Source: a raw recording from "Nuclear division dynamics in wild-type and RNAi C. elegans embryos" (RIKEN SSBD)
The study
A collection of 3D time-lapse DIC recordings of early C. elegans embryos, either wild type or with one gene silenced by RNAi, made to measure nuclear division dynamics. This is one recording of many and was not chosen for what it shows, so it may be uneventful.

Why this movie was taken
It is one of the wild-type (N2) recordings; no gene is silenced and no treatment is stated. Imaging is label-free DIC, so there is no fluorescent marker and grey levels are optical contrast, not the amount of any molecule. The six panels are six focal planes of the same embryo, 3.5 µm apart, in reading order (top row left to right, then bottom row), so a nucleus can pass from one panel to the next. Scale 0.158 µm per pixel. There are 180 frames, 40 s apart, from 0 to 119.3 min; time zero is the start of the recording, and time since fertilisation is not recorded. Anterior is not marked. Each frame was shrunk and divided by its median brightness, so overall brightness changes between frames are not meaningful. 18 frames are missing from this copy and are black; these gaps are not events in the embryo.

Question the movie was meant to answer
When and where do nuclei divide in an untreated early embryo, and how do their number, size and position change over time?

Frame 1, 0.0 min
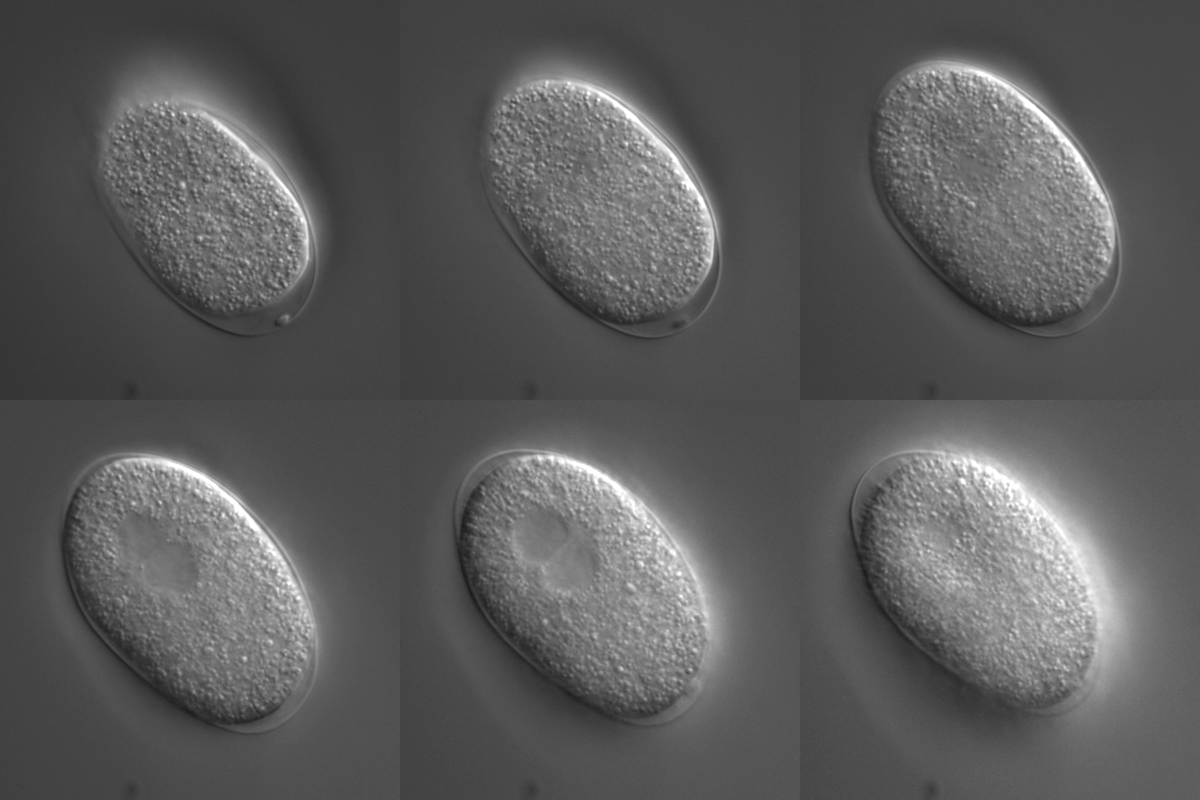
This is a one-cell *C. elegans* zygote, caught as its egg and sperm pronuclei meet and before any division. A single yolk-rich cell fills the eggshell. Its cytoplasm is packed with refractile granules, while the pronuclei exclude them and appear as smooth discs in DIC. Two such discs lie pressed together in the fourth and fifth focal planes, with a distinct boundary between them, so both nuclear envelopes still seem largely intact.

The pair sits well off-centre, toward one end of the cell. In other work, the egg pronucleus migrates along sperm-derived microtubules to meet the sperm pronucleus in the posterior half. That end is therefore probably posterior. A small body between the cell and the shell at the opposite end, probably a polar body, fits this, since polar bodies usually mark the anterior.

Normally, dynein pulling on microtubules then centres and rotates the pronuclei with their centrosomes, the envelopes break down, and PAR polarity shifts the spindle posteriorly, giving a larger AB and a smaller P1 cell. Later divisions follow lineage-specific clocks. With no gene silenced, this recording can provide a baseline for the timing, position and size of nuclei. The cell outline is smooth, with no cleavage furrow.

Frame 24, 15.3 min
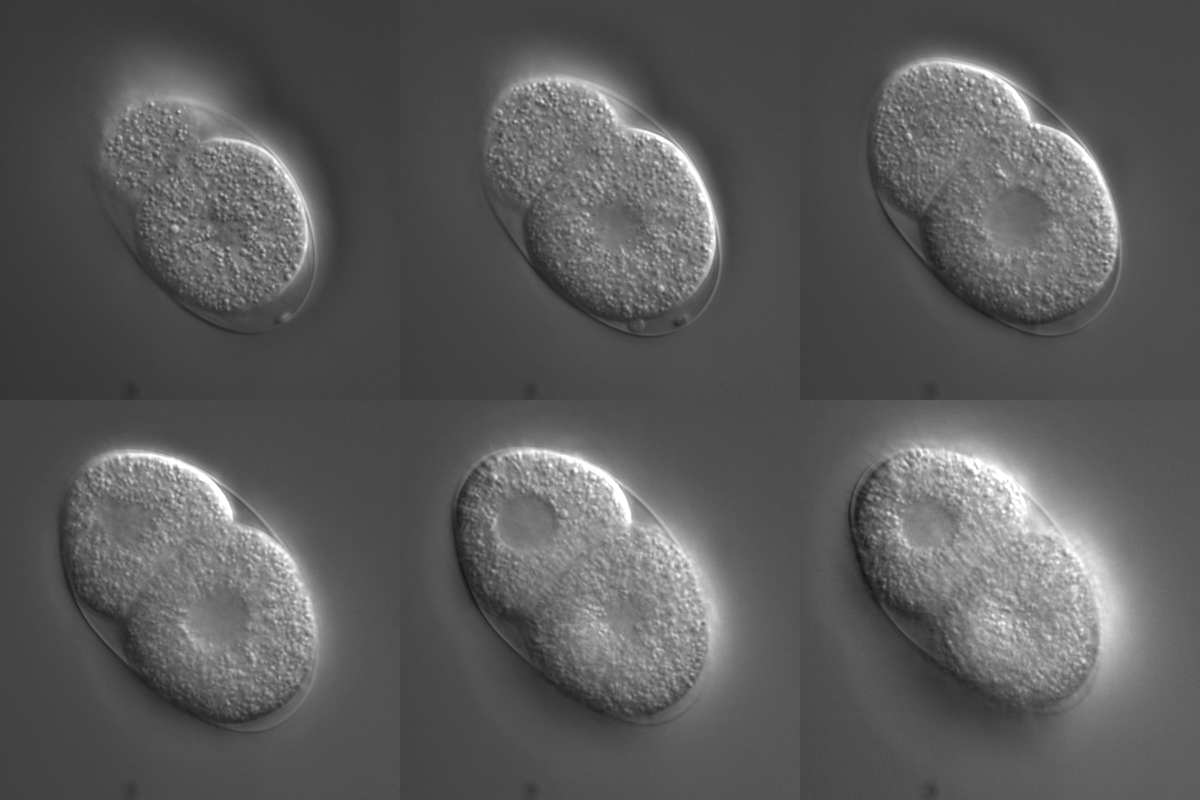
The zygote has completed its first asymmetric division, and both daughters are now in interphase or early prophase. The pronuclei centred by 2.7 min, still paired, and by 5.3 min no smooth nuclear disc remained, consistent with envelope breakdown and spindle assembly. By 8.0 min a furrow had cut the cell unequally, presumably at a site set by the posteriorly displaced spindle.

The larger cell lies beside the polar body, supporting the earlier polarity call: it is AB, and the smaller cell is P1. Nuclei had reformed by 10.0 min, with AB's close to the new boundary. It then moved toward the cell centre, probably drawn by its centrosomes and microtubules, and both nuclei enlarged, as expected when nuclear import resumes.

Granules in AB now radiate around a spot in the first plane, above its nucleus. This is probably a growing centrosomal aster, hinting that AB is preparing for mitosis on an axis tilted through the focal planes. Neither nucleus has broken down.

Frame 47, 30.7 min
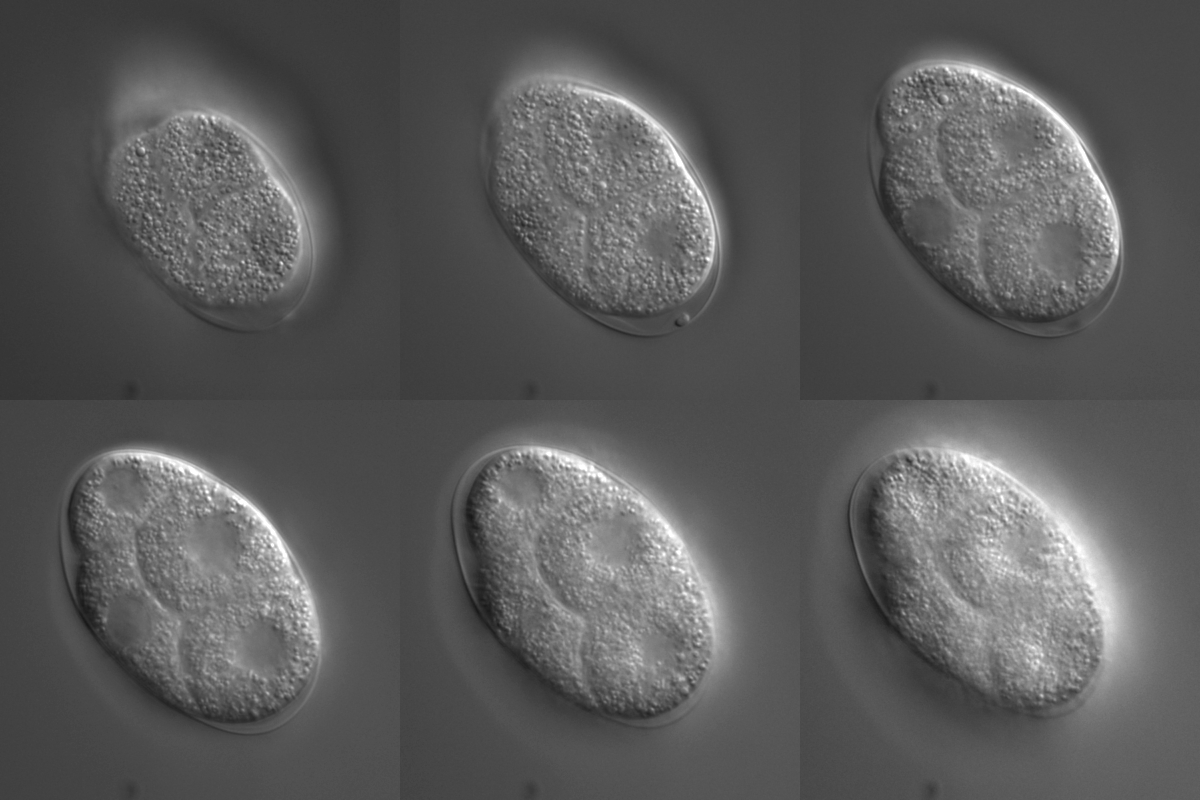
The embryo has gone from two cells to four, with AB dividing before P1. AB lost its clear nuclear disc by 18.0 min while P1 kept one, and AB had split by 20.7 min. P1 then elongated along one flank and divided unequally by 22.7 min into small posterior P2 and larger EMS. In other work P1 lags AB by roughly 2 min because of a stronger replication checkpoint and less PLK-1, which activates CDC25 (PMC7859328).

AB's spindle changed direction as it divided. At 18.0 min it still ran through the depth of the cell, with yolk-free spots in the first and fifth planes, as the aster had suggested. By 19.3 min it lay elongated within the focal plane, across the egg. Such spindle skews are driven by chiral cortical flows in other work (PMC7394549), and the stiff eggshell probably helps push the cells into this diamond. ABa now lies beside the polar body, ABp occupies the dorsal flank and EMS the ventral one.

All four nuclei have reformed and enlarged, with P2's smallest. The cells have also flattened together as they left mitosis. P2 now touches ABp and EMS, contacts known to carry Notch and Wnt signals respectively, though DIC cannot show signalling.

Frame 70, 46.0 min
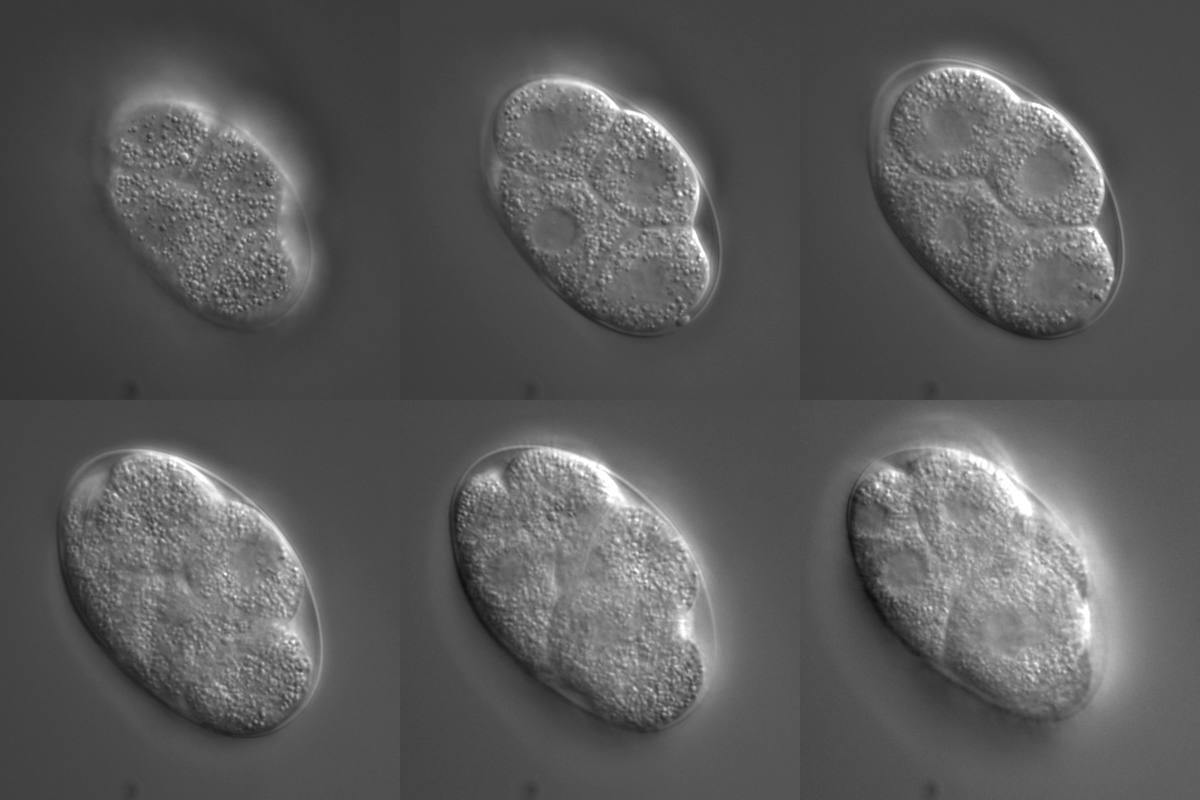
The embryo has gone from four cells to a probable eight, again in lineage order. Both AB daughters had divided by about 34.7 min, while the EMS and P2 nuclei were still visible. The EMS nucleus lost its outline around 35.3–36.0 min, and by 37.3 min a new boundary in the deep planes set off a rounded cell beside P2, probably E, while its sister, probably MS, kept the shallow planes. P2 furrowed last, near 40.7 min, and by 43.3 min had produced a larger cell and a smaller one at the posterior tip, presumably C and P3. This repeats the unequal germline division and extends P2's delay behind AB's daughters.

The AB daughters' products now occupy different depths, as expected from their roughly left-right spindles, although handedness cannot be read without knowing the viewing side. The probable MS nucleus is small and sharp, consistent with its later birth.

The most anterior AB descendant's nucleus had a crisp rim at 43.3 min but is now diffuse, suggesting that its envelope is breaking down for the next AB round. Its neighbours still have clear nuclei, so any AB synchrony is not exact.

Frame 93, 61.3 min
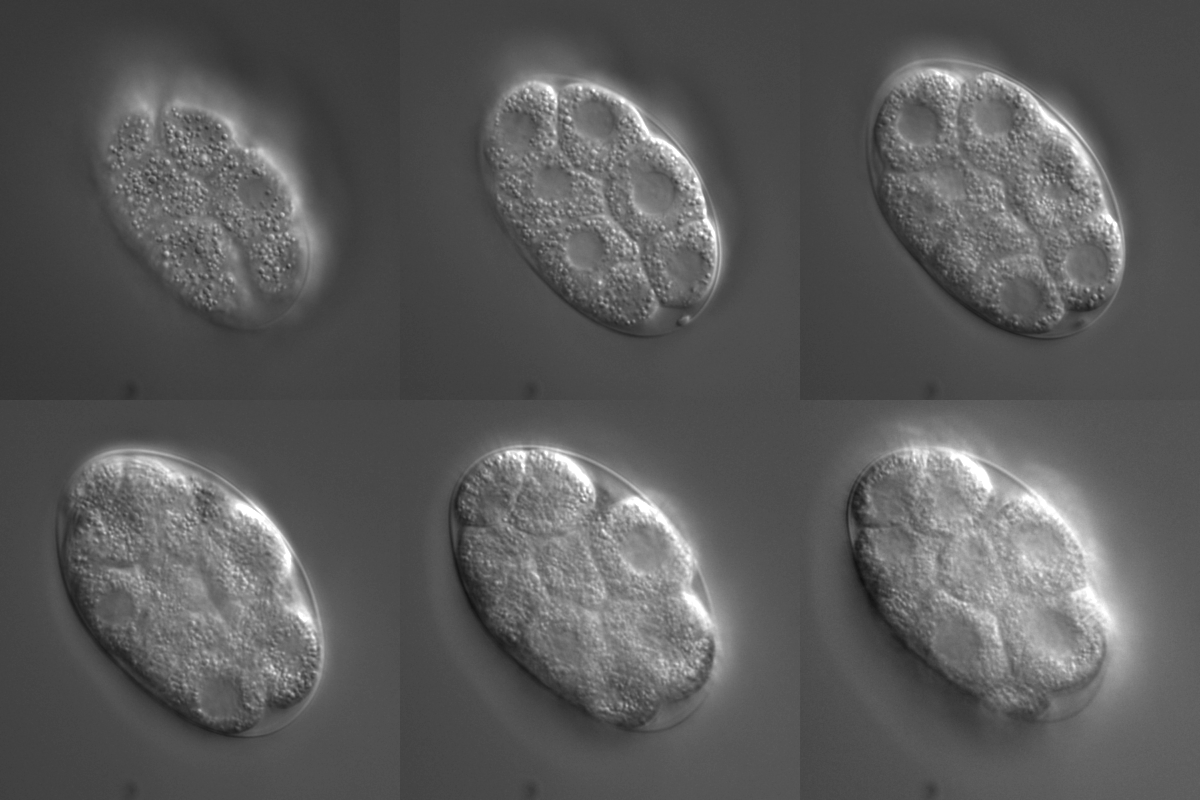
The embryo has completed another lineage-ordered round of cleavage, moving from about eight cells to roughly fifteen. The AB cells went first. The anterior cell, whose nucleus had become diffuse, was furrowed by 48.7 min, and new boundaries and reformed nuclei marked other AB daughters by 51.3 min, so their mitoses were close but not exactly synchronous.

MS followed: its enlarged nucleus lost its outline around 53.3 min, and a rounded daughter had separated toward the anterior by 55.3 min. E divided just behind it. Its nucleus, beside P3 in the deep planes, lost its rim by 54.0 min, its cell lengthened along the flank, and by 56.6–58.0 min two smaller nuclei lay there, one shallower and one deeper, probably Ea and Ep. C probably came next: its large nucleus faded by 58.7 min, and two cells now occupy its place. Presumed P3 still has a nucleus and shows no furrow, consistent with the slow germline clock.

Most cells are now in interphase. AB's round took roughly 13–15 min, while C's probably took nearer 18. The nuclei are generally smaller than in the four-cell embryo, as expected when cleavage partitions a fixed cytoplasmic volume without growth.

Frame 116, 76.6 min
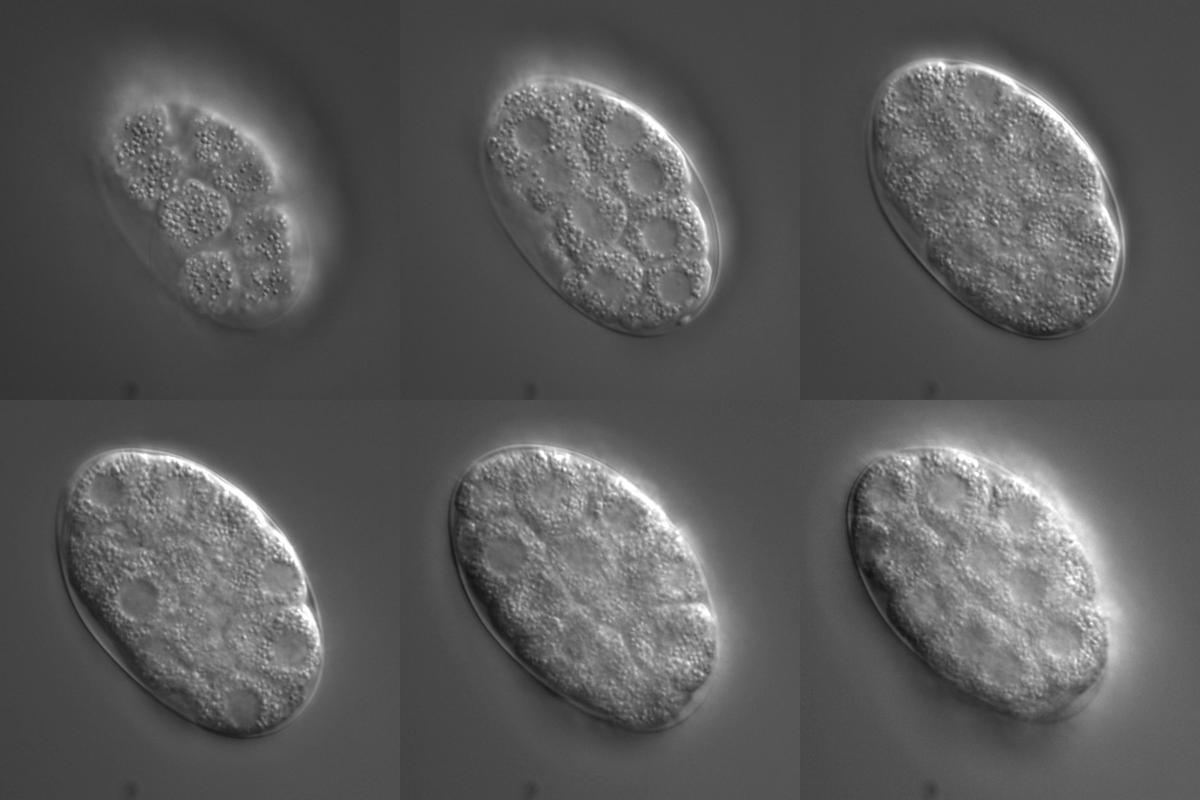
The embryo has completed another AB round, rising from about fifteen cells to probably the mid-twenties. Large AB nuclei lost their outlines around 63.3–64.6 min, the cells cleaved at about 65–66 min, and pairs of smaller nuclei had reformed by 66–68 min, clearest beside the polar body. This round took roughly 17–18 min, against 13–15 before, consistent with the gradual lengthening of embryonic cycles known from other work.

Two neighbouring cells in the shallow planes, probably the MS daughters, kept large nuclei through AB's division and then divided one after the other. The more posterior lost its nuclear outline at about 74.0 min, was stretched out by 74.6 min and had split by about 76.0 min. The other rounded up with its outline fading from 75.3 min. That gives MS's daughters a cycle near 20 min.

New boundaries near the posterior tip at 64.0–66.6 min could include P3 dividing into P4 and D, but crowding hides the parentage. Both E daughters' nuclei stayed intact throughout. The shallower one now lies about 3 µm further from the ventral shell than at 61 min, which may be an early sign of gastrulation, since Ea and Ep begin to internalise ventrally at the 26-cell stage (PMC3583717), though a nucleus can also shift within its cell.

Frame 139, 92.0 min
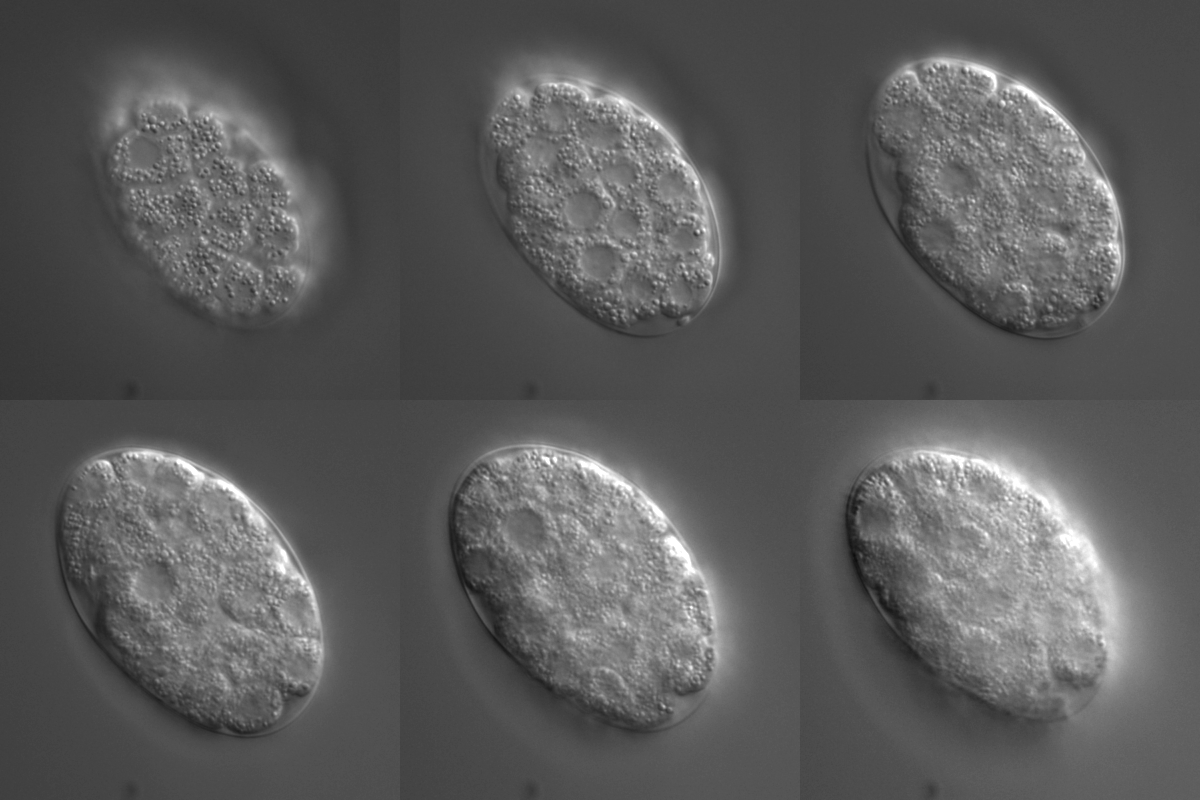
The embryo has completed another AB round, taking it from the mid-twenties to probably the low or mid forties of cells. Anterior AB nuclei stayed large and crisp until 86.6–87.3 min and lost their outlines by 88.6 min as their envelopes broke down. Their cells cleaved at about 89–90 min, and by 92.0 min several held small reformed nuclei. This round took roughly 25 min, against 17–18 before, so the cycle is still lengthening.

Two large posterior nuclei in the fifth plane faded near 82 min, and bulging cells with new clefts followed at 83–84 min. They are probably C daughters, since the presumed MS daughters had just divided.

The two E daughters' nuclei persisted through AB's mitosis, and both have moved inward. Followed from E's division, each now lies about 6 µm further from the ventral shell than at 61 min, while the egg stayed still, and the shell space beside that flank has widened. This fits ingression of Ea and Ep, which in other work gain a G2 phase (PMC9641140) and sink as their outer surfaces contract and neighbours seal over them (PMC3583717). Here the nuclei show the movement, but neither contraction nor closure can be seen, and lineage was not traced with a marker.

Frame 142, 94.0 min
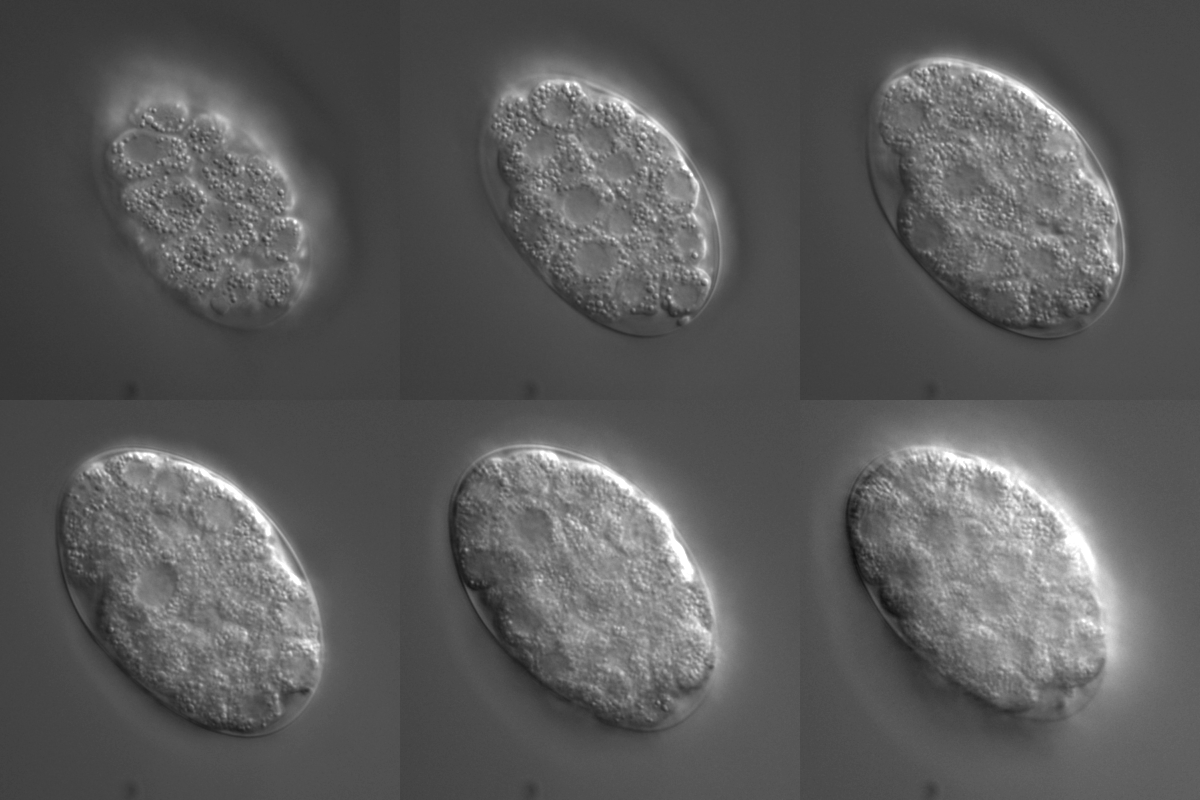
The recent AB daughters are leaving mitosis and rebuilding interphase nuclei. Near the probable polar body, cells bulging into the shell space show clearer smooth centres by 94.0 min. In the third plane, a boundary that sharpened from 92.6 min now separates two cells with pale nuclear areas on either side, so these are probably sisters. As envelopes reseal, nuclear import should swell the nuclei and push granules aside, which is why DIC shows them within minutes of cleavage.

Recovery is not uniform: some flank cells remain rounded, with deep clefts, probably because cortical tension and adhesion have not yet returned to interphase levels.

The large nucleus in the fourth plane, probably an E daughter's, keeps its outline and inward position, so its cell remains out of step with AB. About 38 min have passed since E divided, far longer than AB's last cycle, as expected with an added G2 phase. In the first plane, another cell's large nuclear clearing has become elongated. This may be early mitotic change or a shift in depth; no division is visible. Whether surface cells have closed over the E daughters still cannot be seen.

